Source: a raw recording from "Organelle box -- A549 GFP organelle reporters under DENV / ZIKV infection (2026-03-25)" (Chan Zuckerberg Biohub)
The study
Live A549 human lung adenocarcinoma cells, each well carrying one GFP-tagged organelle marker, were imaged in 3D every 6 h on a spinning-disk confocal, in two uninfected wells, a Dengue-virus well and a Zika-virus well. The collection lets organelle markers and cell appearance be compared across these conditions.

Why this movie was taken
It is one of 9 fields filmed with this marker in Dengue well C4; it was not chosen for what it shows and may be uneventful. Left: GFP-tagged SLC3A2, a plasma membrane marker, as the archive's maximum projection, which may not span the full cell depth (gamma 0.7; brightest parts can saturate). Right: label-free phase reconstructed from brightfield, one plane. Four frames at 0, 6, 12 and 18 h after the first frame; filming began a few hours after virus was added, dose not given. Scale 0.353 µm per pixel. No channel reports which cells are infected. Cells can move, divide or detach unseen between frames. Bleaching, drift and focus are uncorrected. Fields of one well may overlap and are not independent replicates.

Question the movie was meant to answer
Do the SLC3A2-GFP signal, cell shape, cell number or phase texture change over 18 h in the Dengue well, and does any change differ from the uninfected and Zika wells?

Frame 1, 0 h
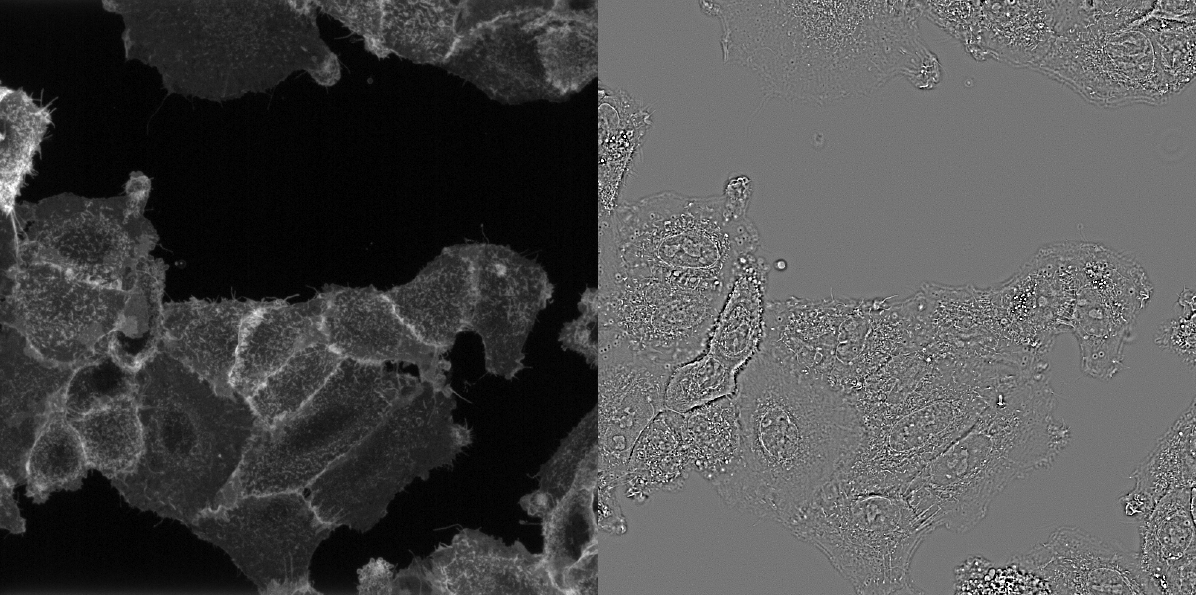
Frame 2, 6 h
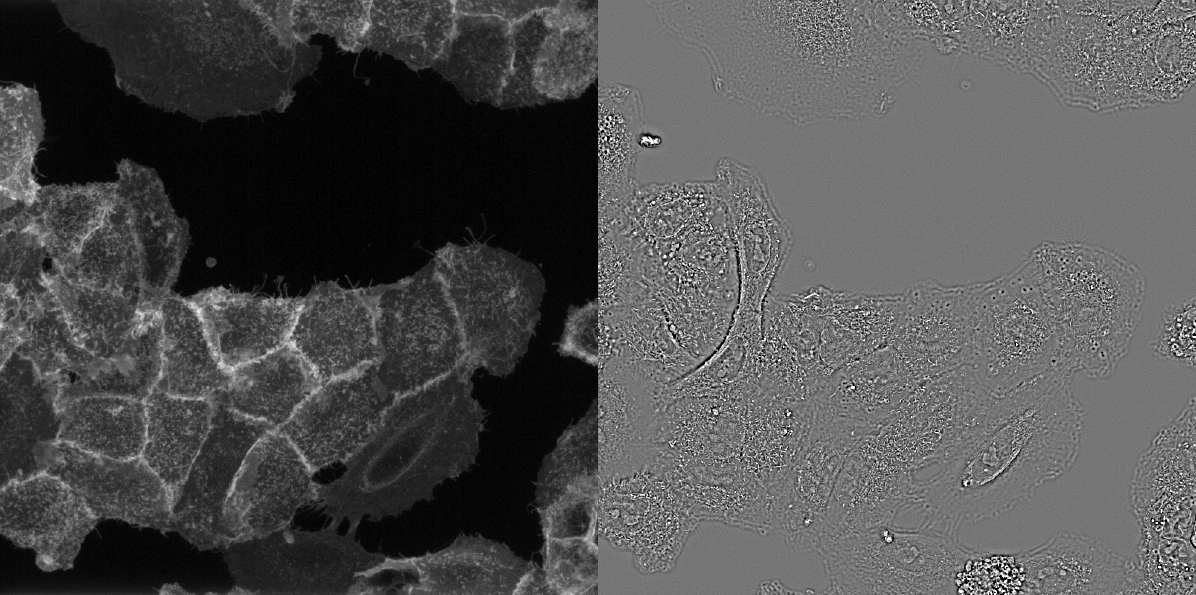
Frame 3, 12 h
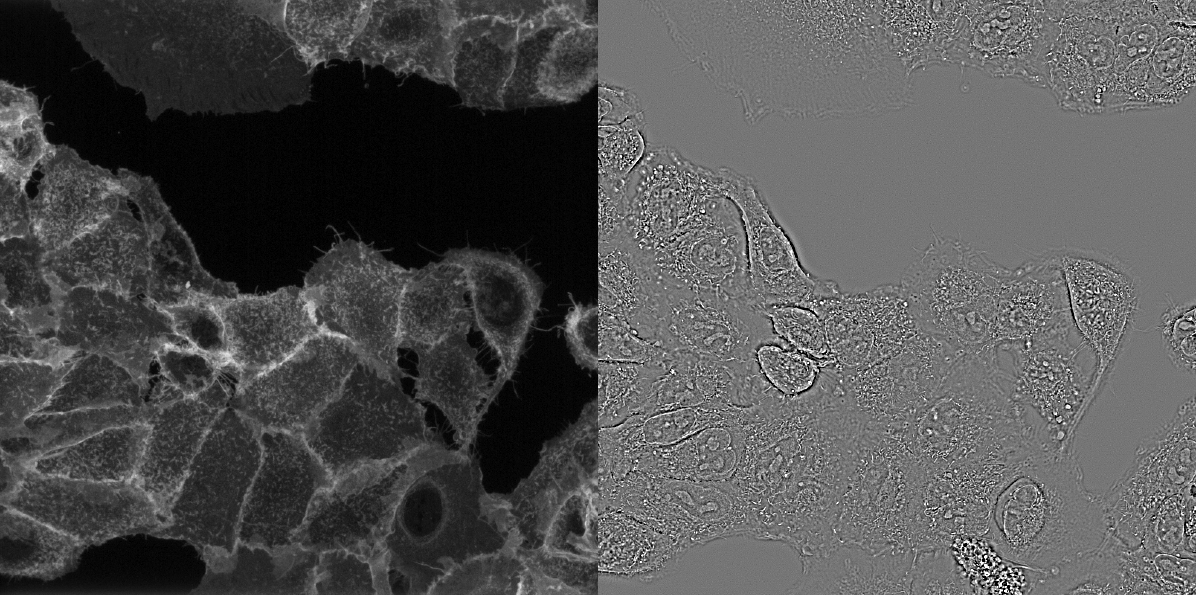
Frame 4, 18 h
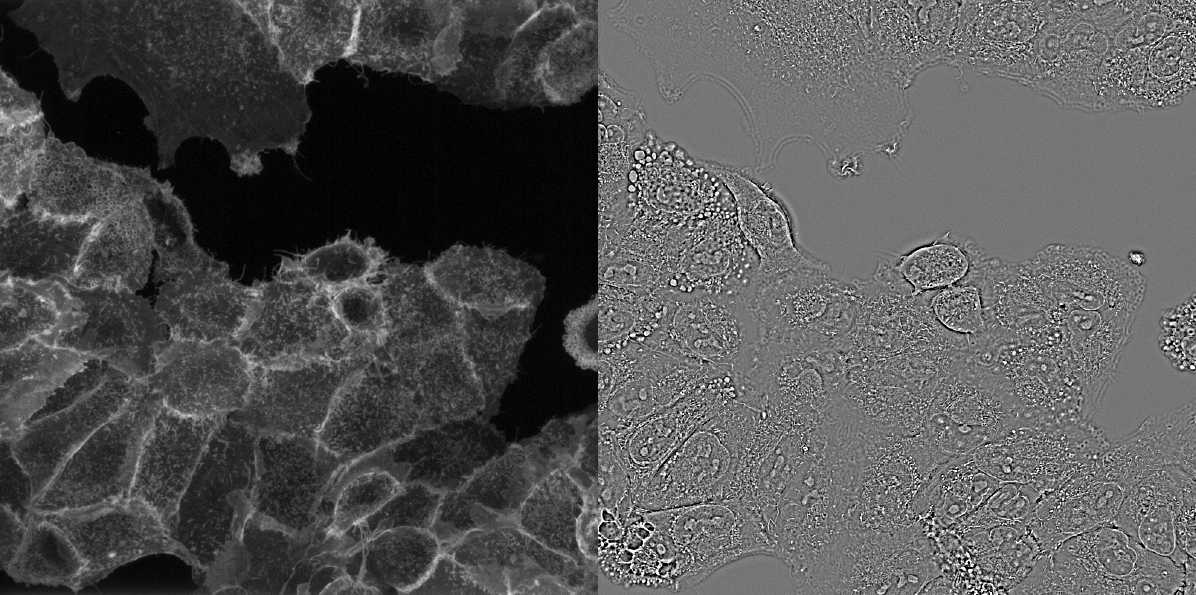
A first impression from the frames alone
SLC3A2 surface streaks give way to small marker-lined rings as round bodies accumulate. Seen: these cells carry short SLC3A2 streaks at 6 h, an intermediate texture at 12 h, and a pitted or ringed texture at 18 h, when phase shows many round bodies in the same cells, some bulging from the edge. Most neighbours keep streaks, so the change is cell by cell. Inference: surface membrane is being remodelled into blebs or taken in as large plasma-membrane-derived vacuoles (macropinosome-like), possibly using membrane once held in microvilli. Alternatively, streaks are merely displaced around bulges from below. Similar SLC3A2-lined bodies occur in uninfected wells, so stress or cell state may be enough, but the streak-to-ring conversion ties a membrane change to a phase change in the same cells.

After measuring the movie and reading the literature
Cell surface changes from streaks to blister-like rings
In a Dengue-exposed well, the surface of one measured lung cancer cell changed over hours from short streaks to a honeycomb of small rings, probably ordinary surface blisters seen from above, and similar bodies appear in two of three uninfected fields examined.

What cannot be shown comes first. A body-by-body link between SLC3A2 rings and phase bodies was tested and not supported; only 2 of 5 large bodies checked by hand in the ringed cell have a GFP rim. The test failed equally on bodies whose rims are visible by eye, so it does not refute the link. Z-sections and fast imaging, needed to prove blebs, are unavailable.

What is seen: in 1 of the 2 cells named, the upper-left edge cell, fine surface streaks give way to packed rings. Ring-template density rises 0.00, 1.04, 2.50, 4.82 per 1000 px at 0, 6, 12, 18 h, against 0.32-1.54 in streaked boxes, one different cell per frame. Its 18 h patch is the densest window in 24 frames of six movies, though selected after seeing it. The lower cell looks ringed but is not separated by the detector, and the 95th percentile score does not separate even the upper cell. Global sharpness and brightness are steady. Identity across 6 h gaps is by position and neighbours.

The best explanation, about 0.7, is plasma-membrane blebs. Marker-lined bumps bulge into the medium at this cell's margin and, more clearly, in another Dengue field and an uninfected field. Rings continue over the nucleus. Bodies have a bright centre and dark halo, clearly in 4 of 5, whereas 5 of 5 vacuole-like bodies in the same frame have the reverse order, which argues against fluid vacuoles. Lipid or lamellar bodies under the surface remain possible for those without a rim. The maximum projection itself makes a ring from the sides of a bulge, and crossing streaks make a few chance rings.

Similar bodies appear by eye in 3 of 5 other movies: 1 of 1 Dengue, 2 of 3 uninfected, 0 of 1 Zika. They are not specific to virus; whether Dengue changes their frequency was not tested. In uninfected1_8 they were present at 0-12 h and absent from that region at 18 h, which suggests but does not prove reversal in the same cells.

There is no source paper. Dense bleb-like protrusions storing surface are known in rounded cells (PMC4807848), spontaneous and subset blebbing in HT1080 (PMC10778383), and a marker of microvillus-like protrusions on blebs in PMC13213987. What is left as new is one attached A549 cell showing the succession with this marker. Exchange of membrane between streaks and blebs is inference, and the cause of blebbing is untested.

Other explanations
1) Lipid droplets, lamellar bodies or lysosomes beneath or denting the surface: about 0.14. For: phase-bright; 3 of 5 large bodies in A lack a GFP rim (39). Against: marker-lined bumps beyond the edge, ring field over the nucleus. Both blebs and such bodies may coexist.
2) Plasma-membrane-derived fluid vacuoles (macropinosome-like): about 0.08. Against: opposite phase contrast to the vacuole-like bodies at lower left (26, 39), edge protrusion. Not excluded, because contrast in one filtered phase plane depends on focus, and those reference vacuoles are identified by appearance only. They show no clear GFP peak at the rim, though GFP rises outward in 2 of 5 (39).
3) Flat honeycomb of microvilli or ridges, or chance loops of streaks: about 0.08. For: streaked boxes give 0.3-1.5 hits per 1000 px. Against: 4.82 in A and margin bumps.
Separate question, cause: a Dengue effect is unsupported (2 of 3 uninfected fields show similar bodies) but a change in frequency is untested. Early apoptosis cannot be excluded for individual cells; nuclei look intact, and the uninfected1_8 region lacked rings later, though cells could not be followed with certainty.

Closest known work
Nearest: PMC4807848 (opened in part): rounded cells covered by dense packed bleb-like protrusions that store excess surface; it cites Erickson and Trinkaus 1976, 'Microvilli and blebs as sources of reserve surface membrane during cell spreading' (title only, not opened). Same: packed small blebs as a surface state. Differs: rounded cells, not attached A549 with SLC3A2-GFP.
PMC10778383 (opened in part): 0-5% of untreated HT1080 cells bleb spontaneously; induced blebbing affects a subset and is reversible. Same: cell-by-cell blebbing. Differs: cell line and inducer.
PMC13213987 (opened in part): PODXL, which localises to microvillus-like protrusions, covers blebs uniformly. Differs: Ba/F3 cells, other markers.
PMC1082913 (abstract only): huge vacuoles in Dengue-exposed monocytes; different bodies and cells.
Left as new: only the SLC3A2 streak-to-ring succession in one attached A549 cell.

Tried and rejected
Ring detector at NCC 0.7 found 2 hits in main frame 4, so it failed its positive control. The revised detector (19, 24) finds cell A but not B at 0.55, and its field rates (0.44-0.98 per 1000 px) do not separate conditions; some high windows, e.g. 5.6 at (425,458) in main frame 3, were not checked by eye. The ring-body shift test (24) came out non-supportive and also failed on visibly rimmed bodies. The census part of a check hit a memory error and was rerun in a check.

